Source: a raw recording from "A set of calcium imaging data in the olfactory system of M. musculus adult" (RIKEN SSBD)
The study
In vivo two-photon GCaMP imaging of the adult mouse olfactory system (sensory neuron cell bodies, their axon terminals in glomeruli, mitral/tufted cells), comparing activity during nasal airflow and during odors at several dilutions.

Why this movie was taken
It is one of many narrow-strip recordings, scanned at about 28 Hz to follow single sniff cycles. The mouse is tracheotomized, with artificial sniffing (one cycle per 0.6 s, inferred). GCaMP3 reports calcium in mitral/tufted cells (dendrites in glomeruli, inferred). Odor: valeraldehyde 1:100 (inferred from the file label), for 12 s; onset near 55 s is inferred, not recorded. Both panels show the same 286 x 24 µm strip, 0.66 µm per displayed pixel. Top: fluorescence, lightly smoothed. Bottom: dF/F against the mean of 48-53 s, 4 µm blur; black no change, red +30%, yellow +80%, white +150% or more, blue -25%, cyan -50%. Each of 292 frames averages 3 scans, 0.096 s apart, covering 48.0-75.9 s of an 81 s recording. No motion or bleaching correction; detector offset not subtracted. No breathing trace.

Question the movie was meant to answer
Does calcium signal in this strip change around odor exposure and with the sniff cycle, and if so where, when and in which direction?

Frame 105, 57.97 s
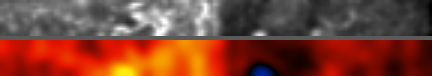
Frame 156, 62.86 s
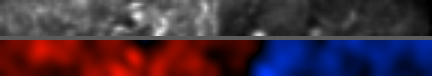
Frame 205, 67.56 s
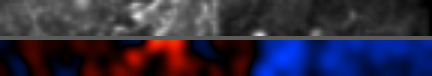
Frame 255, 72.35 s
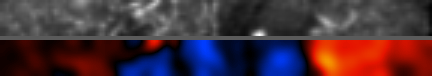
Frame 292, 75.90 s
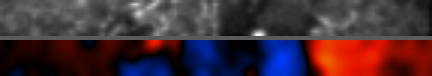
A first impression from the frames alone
A suppressed glomerular unit regains sniff-locked pulses after odor offset, and they grow over five or six sniffs to far above the pre-odor level. Mitral/tufted dendrites in the far-end neuropil go from about 12% below baseline to pulses of 19% at 68.5 s and about 54% by 71.6 s. They still pulse at about 37% at the end (seen). Pre-odor airflow peaks were at most about 7%, so a simple return of airflow drive is not enough. Gradual growth fits sensory axons leaving adaptation or block while odor falls back into their working range. Sensitization to airflow or post-inhibitory excitation of the tufts are alternatives (inference). If residual odor is the cause, the unit reads a lower concentration better than the delivered one.

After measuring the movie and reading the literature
Silenced smell unit pulses again after odor ends
A patch of mouse smell-relay dendrites that responded strongly to an odor and then fell silent while the odor continued starts pulsing with each sniff about a second after the odor appears to end, about five times more strongly than before the odor, in all four recordings of this one field.

What could not be tested comes first. There is no odor sensor, sniff trace, blank trial or weaker dose, so the cause of this event is inference. One test I had relied on failed its control: the after-odor pattern matches the odor-onset pattern (r = 0.94-0.97), but it also matches the pre-odor airflow pattern (0.74-0.90), so it identifies the unit, not the drive.

The observation itself is real, in 4 of 4 recordings of one field. Far-end mitral/tufted dendrites respond strongly when odor arrives, decay within about five seconds and sit about 11% below baseline late in the exposure. After the left and middle strips stop following the odor (last pulses 66.3-67.0 s), the far end lifts at 67.75-68.04 s and pulses with each sniff. In the main movie the colour panel gives peaks of 18.5% near 68.5 s, 53% near 71.6 s and 40% at the end, against at most 7% before odor. Absolute values depend on an unsubtracted detector offset; sniff-frequency amplitude is 4.5-5.1 times its pre-odor value across the four trials. It then declines in all four. Sniff-frequency motion is at most 0.03 um and saturation negligible. Averaging three scans damps pulses slightly and cannot create them in one region.

The favoured account, about 60%, is the first reader's with "axons" left open: a sensitive unit overdriven by the full dose re-engages as odor falls. It is the earlier responder at onset, and its rebound pulses start earlier in the sniff than airflow pulses, then drift later, in all four trials. The size of that advance depends on the assumed sniff clock, from 157-186 ms at 1.660 Hz to 28-55 ms at 1.672 Hz.

A true OFF response or sensitization to clean air remains open at about 28%. The left strip's slow, unlocked rise after offset in all four trials is not explained by residual odor. The round neighbour, equally strong at onset and also suppressed, does not rebound, so suppression alone is not enough.

The nearest paper I opened, PMC13066794, reports rebound excitation in mouse mitral/tufted glomeruli suppressed by odor, with ON and OFF groups nearly exclusive. What is left as new is one unit that does both, resolved by sniff. Dose-dependent suppression in sensitive glomeruli (PMC11908152) makes the favoured reading a case of known behaviour. The source paper could not be read; the file label suggests these trials belong to one of its figures.

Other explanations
R1. True OFF excitation or sensitization to clean airflow. About 28%. For: unit is below baseline late in odor; OFF excitation after suppression is reported in mouse mitral/tufted dendrites; the after-odor map also fits the airflow map; phase advance is clock-dependent; the left strip's unlocked rise shows some offset change beyond odor pulses. Against: early phase advance in 4 of 4; the equally suppressed round unit does not rebound, so suppression is not sufficient; in PMC13066794 ON and OFF groups are nearly exclusive, while this unit is a strong ON responder.

R2. Flow or pressure change at valve closure. About 7%. For: timing. Against: builds over 4-6 sniffs, and mid-strip airflow-like pulses do not grow (0.3-0.7x). Untested without a flow trace.

R3. Release from lateral inhibition when left/mid stop. About 4% alone; may contribute.

R4. Motion, focus, bleaching, averaging or display artefact. Under 1%. Sniff-frequency motion at most 0.03 um, saturation at most 0.083%. Each frame averages 3 scans (0.096 s), which slightly damps a 0.6 s cycle and cannot create one 5x larger after odor in one region. An aliased heartbeat is not measured, but the spectrum peaks at about 1.64 Hz with a second harmonic near 3.3-3.4 Hz in 3 of 4 (3.28 Hz also fifth in the other list of 4 trials) and would not start at offset in one unit. The baseline-ratio display rescales size but not timing or region. The excerpt starts at 48.0 and stops at 75.9 s, so full decay is unseen.

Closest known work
Nearest: PMC13066794 (opened, passages read): Thy1-GCaMP6f mitral/tufted glomerular dendrites, awake mice. Same: after odor ends, some glomeruli suppressed during odor show rebound excitation. Differs: ON and OFF glomeruli nearly exclusive. Left as new here: one unit that is strongly ON, then suppressed, then ON again, resolved sniff by sniff (4 of 4 trials, one field). I saw no sniff-by-sniff growth in the passages read.

PMC11908152 (opened, passages read): non-monotonic concentration curves, stronger in more sensitive mitral/tufted glomeruli. Differs: steady doses; my searches for adaptation or odor removal found no match.

PMC4585128 (opened, passages read): glomerular habituation after 30 s of odor, attributed to sensory neurons; cites Lecoq et al. 2009 (PMC6666444, not openable). Differs: reduced later responses, not a rebound.

PMC3578271 (opened, passages read): OFF responses in juxtaglomerular neurons. Differs: other cells, transient, shown in a different cell from the ON example.

PMC8059884 (opened, passages read): diverse glutamate input, including slow return after offset; no suppression then return in the passages read.

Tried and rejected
- Map match as evidence for residual odor: withdrawn. I first cited r = 0.94-0.97 with odor onset; the missing control shows the airflow map matches almost as well given its noise (0.74-0.90), as does onset with airflow (0.78-0.88).
- Sniff phase as a decisive test: downgraded. Windows give 1.65-1.67 Hz and the advance shrinks from 157-186 to 28-55 ms between 1.660 and 1.672 Hz. An apparent match of rebound and odor phase relied on the lower clock.
- Motion, saturation, repeated frames as causes: rejected.
- A phase-locked rebound in the round unit: small and not consistently above pre-odor (0.5-2.3x); not claimed.
- "No other region pulses": narrowed; two columns in the main movie do weakly.
- Blank control: a guessed sibling file was not in the list.

